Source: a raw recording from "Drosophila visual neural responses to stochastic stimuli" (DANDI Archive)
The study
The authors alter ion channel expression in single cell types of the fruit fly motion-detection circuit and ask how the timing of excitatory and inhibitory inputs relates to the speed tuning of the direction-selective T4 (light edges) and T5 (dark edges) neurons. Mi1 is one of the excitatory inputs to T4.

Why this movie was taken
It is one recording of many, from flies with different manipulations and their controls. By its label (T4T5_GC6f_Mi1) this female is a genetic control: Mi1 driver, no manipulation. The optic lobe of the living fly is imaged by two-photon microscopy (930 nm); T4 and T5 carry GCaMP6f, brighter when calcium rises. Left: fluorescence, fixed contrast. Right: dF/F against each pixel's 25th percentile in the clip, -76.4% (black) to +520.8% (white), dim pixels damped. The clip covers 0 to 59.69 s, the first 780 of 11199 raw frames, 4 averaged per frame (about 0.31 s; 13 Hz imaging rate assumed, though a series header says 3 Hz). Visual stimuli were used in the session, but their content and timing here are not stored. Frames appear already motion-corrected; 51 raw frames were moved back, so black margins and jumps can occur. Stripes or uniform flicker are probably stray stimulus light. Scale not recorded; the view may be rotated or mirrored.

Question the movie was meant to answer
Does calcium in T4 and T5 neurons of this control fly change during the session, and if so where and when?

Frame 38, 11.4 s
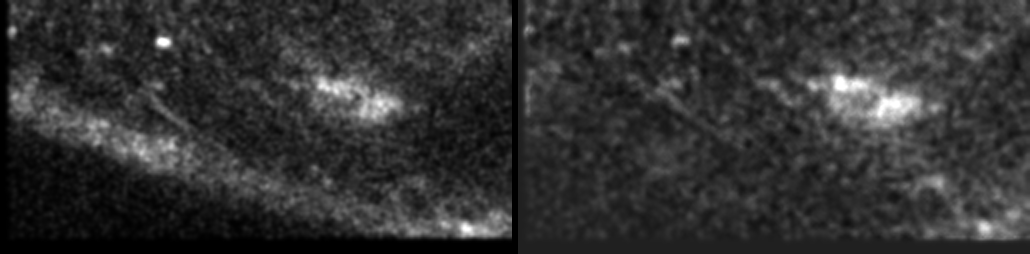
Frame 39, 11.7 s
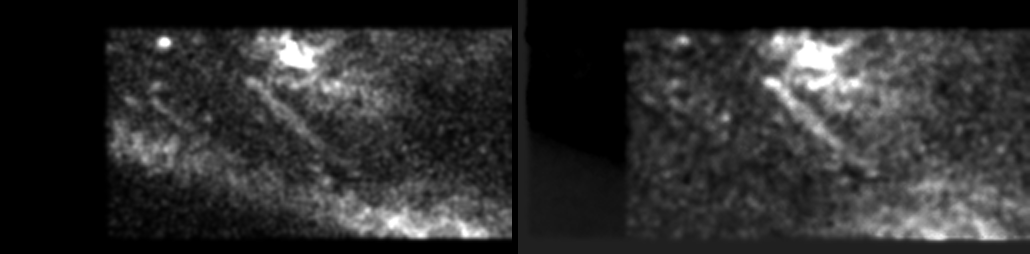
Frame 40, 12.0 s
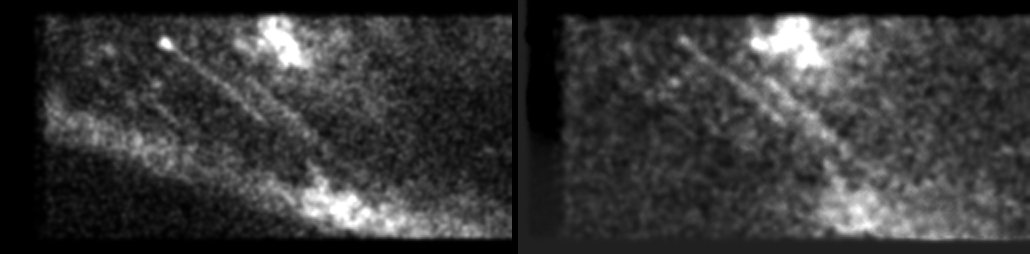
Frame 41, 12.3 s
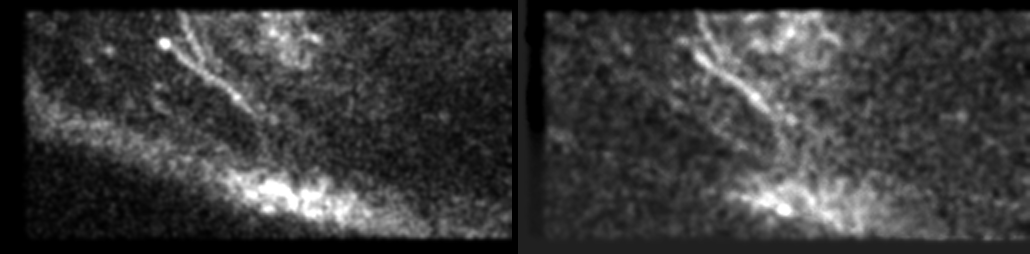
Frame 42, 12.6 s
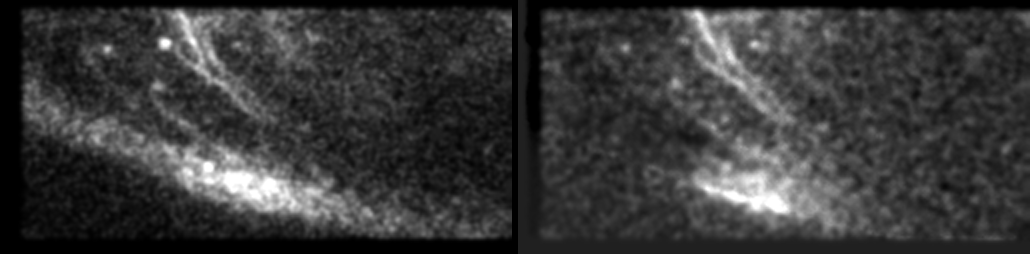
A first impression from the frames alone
One stretch of the band responds twice, about 3 s apart, during a single brightening. Seen: at 10.2 s the near half is bright as far as roughly mid-band. By 11.4 to 11.7 s the middle is back near rest while the arbor and far end light. At 12.6 to 13.2 s the sweep from the far end re-enters the same middle stretch. Established: the medulla keeps a map of visual space, so one edge should normally excite a given column once. Inference: the stretch may contain two interleaved T4 groups with separated receptive fields, or the optical section may cut a curved map so that columns seeing different places overlap. Two successive stimulus edges, or a T4 response to the luminance ramp plus one to the edge, are alternatives. The notes treat the sweep as one ordered wave and do not explain the double activation.

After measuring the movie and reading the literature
One band stretch lights twice per brightening
In a fly probably watching a slow bright edge, part of a band of motion-detecting nerve cells lights up twice, about 3 seconds apart, and the order along the band reverses in the next brightening; a second fly does the same, but the cause could not be tested because the stimulus record is missing.

T4 neurons report moving light edges, and their dendrites lie in a medulla layer that maps visual space. The labelled band is probably that layer (inference). A slow edge should excite each place once, so a stretch that lights twice deserves a check.

First, the limit: the stimulus log and receptive fields are missing, so the cause cannot be tested. What follows is a tested observation and an inferred explanation.

The double response is real. In the first brightening 7 of 22 band segments (x120-260) show two separate peaks, with or without alignment, against 0 of 88 in quiet windows. At x140-180 the peaks are 0.92 and 1.04 dF/F at 9.8 and 13.3 s. In the next brightening only 3 of 22 segments are double. The core, x140-180, is thus double in 2 of 2 scorable brightenings; the wider stretch in 1 of 2. A third brightening starts weakly and is cut off. Four-frame averaging and the moved frames could blur positions but not create two events 3 s apart.

The later brightening also reverses the order: middle, far end, then near half. In 12 of 12 matched pairs the two times add to 46.1-46.8 s, while their differences vary widely. That is what opposite passes of one edge would give if each territory answers at a fixed edge position. Stray light in other movies rises once per brightening, against two successive edges, though not against edges on separate screens.

Several measurements go against a simple version. The x180-260 part should have been double on the way back, and only 2 of 24 blocks were. Neighbouring territories answer near opposite ends of the path, unlike a smooth map. The near-half response is broad and almost synchronous, so reflected or large-area light remains plausible.

Among 3 other movies with a measurable band, 1 repeats it: a second Mi1 control, with 3 of 10 segments double in the first brightening and 2 matching ones in the second. Another Mi1 control and a Slo-RNAi control show 0 of 10 and 0 of 5. Different fields of view may explain this, but that is untested.

The reader's observation stands, narrowed for the second pass. The proposed overlap of two groups is partly supported; interleaved cells and a curved section are untested. The source paper could not be opened. The nearest opened paper, PMC8769539, maps T4/T5 receptive fields in the lobula plate, and the passages read do not report this. Only the description is new; I expect an ordinary cause in stimulus geometry or sectioning.

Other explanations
1. Two light edges per brightening, in sequence or on separate screens. For: the stray-light plateau. Against: one rise without a fall; 0 of 24 blocks double at x260-340 in A. Separate screens not excluded. 12%.

2. Luminance-change response plus edge response. For: broad, nearly synchronous early phase. Against: in B the near half fires at the end of the rise (36.7 s), and x>260 lacks it. But a local light increment from one screen would fit both passes. 15%.

3. Motion or registration error. Against: the same 7 of 22 segments without alignment, residual shift up to 11 px versus 120-140 px, repeat in another fly. 2%.

4. Optical blur or scatter from neighbouring bright band. For: gradual flank of A2 at x120-150. Against: early response as strong at x220-260 (0.80) as at x100-140 (0.75), then a sharp stop near x260. Could widen the core overlap in B. 5% as sole cause.

5. Intermingled T4 groups with widely separated receptive fields. A special case of the best explanation, not added to the total. For: 12 of 12 small blocks at x140-180 are double. Against: no cells resolved; early-late texture correlation (0.28-0.29) is inconclusive. 5%.

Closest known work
Nearest opened: PMC8769539 (passages). Same: GCaMP6f imaging of T4/T5 populations with ON and OFF edges, linking position to receptive field. Differs: axon terminals in the lobula plate; the passages read describe orderly maps, not one stretch responding twice.

PMC12488493 (opened, passages). Same: T4 dendrites in medulla layer M10 and their map to the eye, with preserved retinotopy and rows that are not straight. Differs: mostly anatomy, no such response in the passages read.

Not opened, abstracts only: PMC5582866, PMC13211874, PMC5047565.

Left as new: only the description of a doubly responding stretch with mirrored timing, in 2 flies, without a tested cause.

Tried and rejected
Registration as cause: detector repeated without alignment, same 7 of 22 in A. Chance: 0 of 88 in quiet windows. Direct stray light: x>260 lacks the early peak. Two successive light pulses: one rise per brightening. Depth split across the band: no clean sublayers. Texture correlation and neighbouring fibres: inconclusive because of residual shifts. Dark-edge trials: too weak. My earlier inclusion of scattered fluorescence as an equal cause of overlap was demoted after the sharp limits; the earlier broad claim for rec_15983027 was narrowed to 3 of 10 segments (A) and 2 matching segments (B). The second fly's x105-205 'A1+B2' sums rest on peaks that mostly fail the detector and are not used.

